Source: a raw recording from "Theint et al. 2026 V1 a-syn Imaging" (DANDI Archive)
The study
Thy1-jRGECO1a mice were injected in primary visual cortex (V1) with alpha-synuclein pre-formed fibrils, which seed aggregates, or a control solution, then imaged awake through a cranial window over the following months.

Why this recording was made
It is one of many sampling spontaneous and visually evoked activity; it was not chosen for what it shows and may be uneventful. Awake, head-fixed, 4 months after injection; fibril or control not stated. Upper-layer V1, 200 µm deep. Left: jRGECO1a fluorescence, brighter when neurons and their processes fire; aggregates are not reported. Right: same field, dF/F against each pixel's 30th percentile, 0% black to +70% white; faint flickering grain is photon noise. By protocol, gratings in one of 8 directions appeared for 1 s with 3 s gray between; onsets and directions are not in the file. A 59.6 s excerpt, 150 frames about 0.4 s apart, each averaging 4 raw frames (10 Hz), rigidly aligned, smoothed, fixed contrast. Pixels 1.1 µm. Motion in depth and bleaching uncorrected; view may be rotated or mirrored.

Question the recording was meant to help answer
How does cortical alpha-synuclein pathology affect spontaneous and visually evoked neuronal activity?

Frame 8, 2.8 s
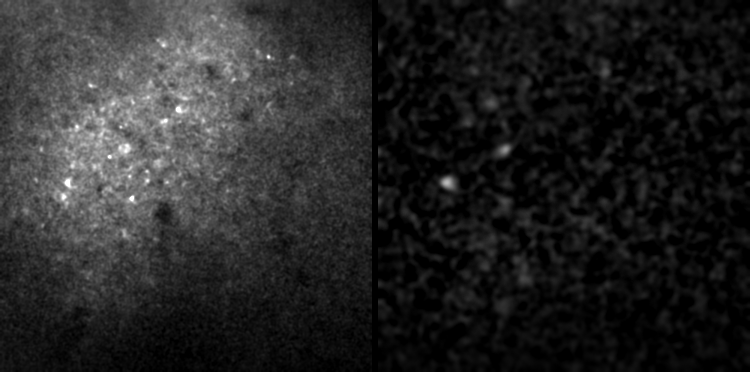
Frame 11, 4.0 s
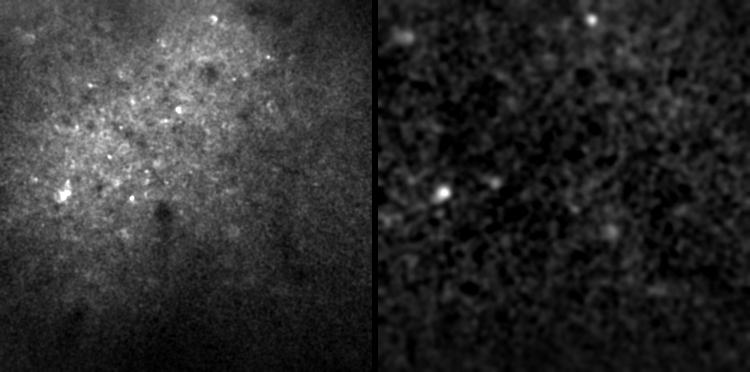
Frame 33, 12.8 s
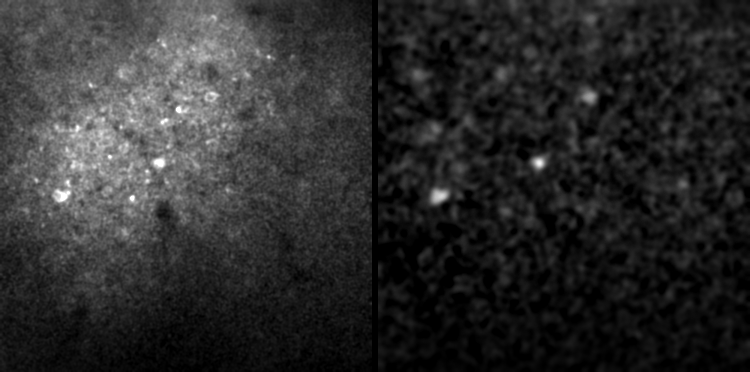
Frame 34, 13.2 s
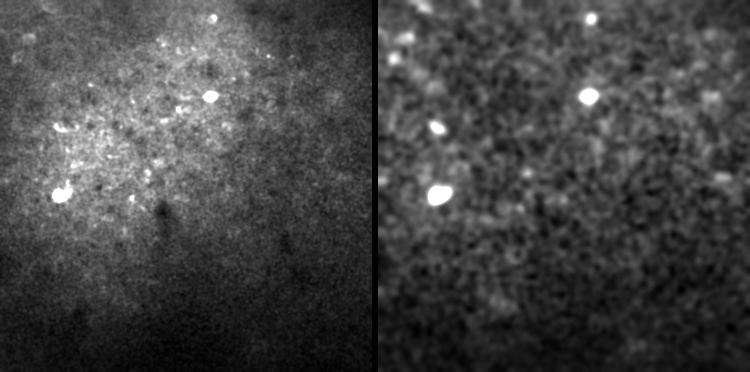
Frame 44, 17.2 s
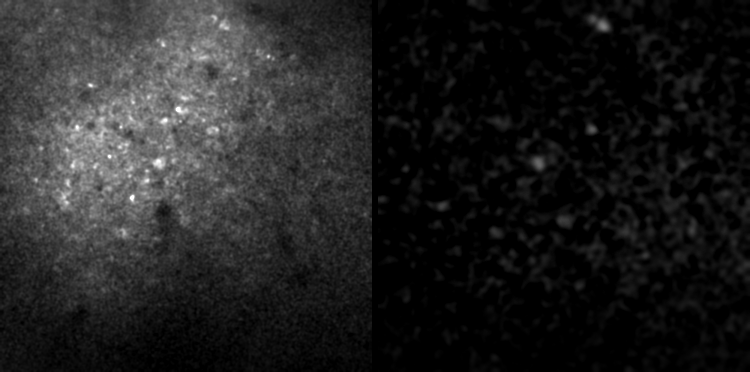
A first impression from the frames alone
A neuron that appears to be switched off at grating onset and returns afterwards. Seen: this ring-shaped soma is active at 2.8 s, not distinguishable at 3.2 s when the neuropil jumps, and active again at 4.8 s. The exchange repeats at 38.8-39.2 s, when it and the upper-edge soma drop out in the frame the neuropil rises. It is also active at 25.2-25.6 and 45.6 s, all between responses. Known: the sensor clears within a frame or two in this line, so a stop in firing is enough to remove the signal. Inference: the cell may be stimulus-suppressed, or prefer gray screen or internal state. Two losses aligned to onset are more specific than a general preference for gaps. A stimulus-locked focal shift and masking by brighter neuropil remain alternatives.

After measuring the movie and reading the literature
A visual-cortex neuron active only between gratings
In one minute of recording from mouse visual cortex, one neuron was active only in the gaps between moving-stripe stimuli, but the tests do not show that the stripes switched it off.

One neuron in mouse visual cortex was active in 22 of 106 gap frames and 0 of 44 grating-response frames. The claim that the grating switches it off needs three tests: a dip at onset, bouts that end at onset more often than chance, and true stimulus times. The first came out against it, the second is marginal and depends on settings, and the third cannot be run.

The first reader's sighting is real. The neuropil rises every 4.0 s, as the protocol predicts, so onsets can be inferred. At 3.2 and 39.2 s the neuron's raw fluorescence fell (0.26 to 0.14 and 0.24 to 0.08) while its surroundings brightened. Masking cannot do that. Alignment was steady and inert puncta did not dim, so a focal shift is unlikely. The upper-edge neuron also fell at 39.2 s.

The neuron was active just before only three of 14 tested onsets and fell at all three. Shuffling its bouts gives p about 0.05 for ending at onset, but 0.10 to 0.61 with other thresholds or without neuropil correction; at ten quiet onsets it did not dip (-0.002 +/- 0.013). Its gap preference is firmer, appearing in both halves, yet p ranges from 0.004 to 0.11 across settings, and the uncorrected jitter test is not significant (0.33). An inert punctum also scores as suppressed after subtraction, so correction inflates the effect.

Four or five of 12 to 18 active cells in this field share the preference. They fire together in a few bouts and are not independent: with correlations kept, p=0.044. Of three other grating movies, one shows a modest excess (13 of 108 cells, or 4 of 108 at lower correction), one shows almost none and one is too quiet; two spontaneous movies show 0-1 cells each.

Frames average 0.4 s, and the sensor in this line halves in 110-180 ms, so any bout end looks abrupt. The one-minute excerpt holds 15 onsets.

I favour a gap-preferring neuron, unresponsive to or weakly suppressed by gratings (about 55%), over chance placement of spontaneous bouts (about 35%). Cause is untested. Neurons suppressed by gratings are a recognised 1-5% in mouse V1 (PMC7591255), so nothing new is established. The source paper could not be opened. A possible anticipatory cell (235,81) fell at five of five onsets but vanishes without neuropil correction and was picked from 28 regions.

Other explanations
(1) Spontaneous ensemble bouts that happened to fall in the gaps: about 35%. For: shared bouts, three informative onsets, no dip at quiet onsets, joint p=0.044. Against: 0/44 response frames, both halves.
(2) Neuropil over-subtraction as the whole account: about 8%. For: an inert punctum (179,108) scores as suppressed (p=0.000 at weight 1.0, 0.0175 at 0.7); target not significant uncorrected on jitter (0.33) or at threshold 0.13 (0.063). Against: raw falls at the named onsets; uncorrected p=0.049 at threshold 0.2.
(3) Stimulus-locked focal shift: about 2%; no puncta dimming or sharpness change. No second plane to exclude it fully.
(4) Masking by brighter neuropil: cannot explain a raw fall at the two onsets; it can hide activity in the dF/F picture elsewhere.
(5) Internal state, locomotion or OFF response: not testable. Bouts start at various delays after offset, which argues against a fixed-latency OFF response (inference).
(6) Pathology: injection group unknown.

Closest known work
Nearest opened: PMC7591255. Mouse V1, drifting gratings in eight directions; cites a small but consistent 1-5% of neurons as suppressed by contrast, plots the suppressed fraction per Cre line, VIP cells a major source. Same: less activity during gratings than blank. Differs: known stimulus times, blank-sweep statistics, Cre-defined types; here Thy1 line, 14-15 inferred trials. Left as new: nothing established; at most a candidate example in another line.
PMC6119723 (opened): review; suppressed-by-contrast neurons in retina, thalamus and mouse V1, citing Niell and Stryker 2008 (PMC3040721 not available).
PMC6181368 (opened): Thy1-jRGECO1a half-decay 110-180 ms, so one 0.4 s frame clears any stopped bout.
PMC8643497 (opened, keyword passages): a-synuclein seeding and cortical dysfunction; only reference-list matches for grating or suppress.
PMC8376248 (not opened; abstract): spontaneous and evoked V1 ensembles.
PMC7092962 (opened): depth and grating responses; no relevant passage.

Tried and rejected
Jitter, shuffled-bout, correlation-preserving, split-half, quiet-onset and threshold tests. Bout-ending hazard: gap-preferring cells 19/28 at onset, but selected on the same data; 12/19 in 315, no excess there over its other phases. Across all 39 cells bout ends at onset are 14/22, unremarkable beside other phases. Counting low-window cells at other phases is not a clean control, because visually driven cells avoid gap windows.
Could processing produce it? Four-frame averaging (0.4 s) is longer than the sensor's half-decay, so it makes any bout end look abrupt. The 30th-percentile baseline and 0-70% display cannot show a dip below baseline. Neuropil subtraction inflates the gap preference. The 59.6 s excerpt from 150 s limits it to 15 onsets and could by chance hold favourable bouts. None makes the raw falls at 3.2 and 39.2 s.
Field matching failed. No match in PMC10727357 and PMC7237886; PMC6948932 and PMC6525101 unavailable.

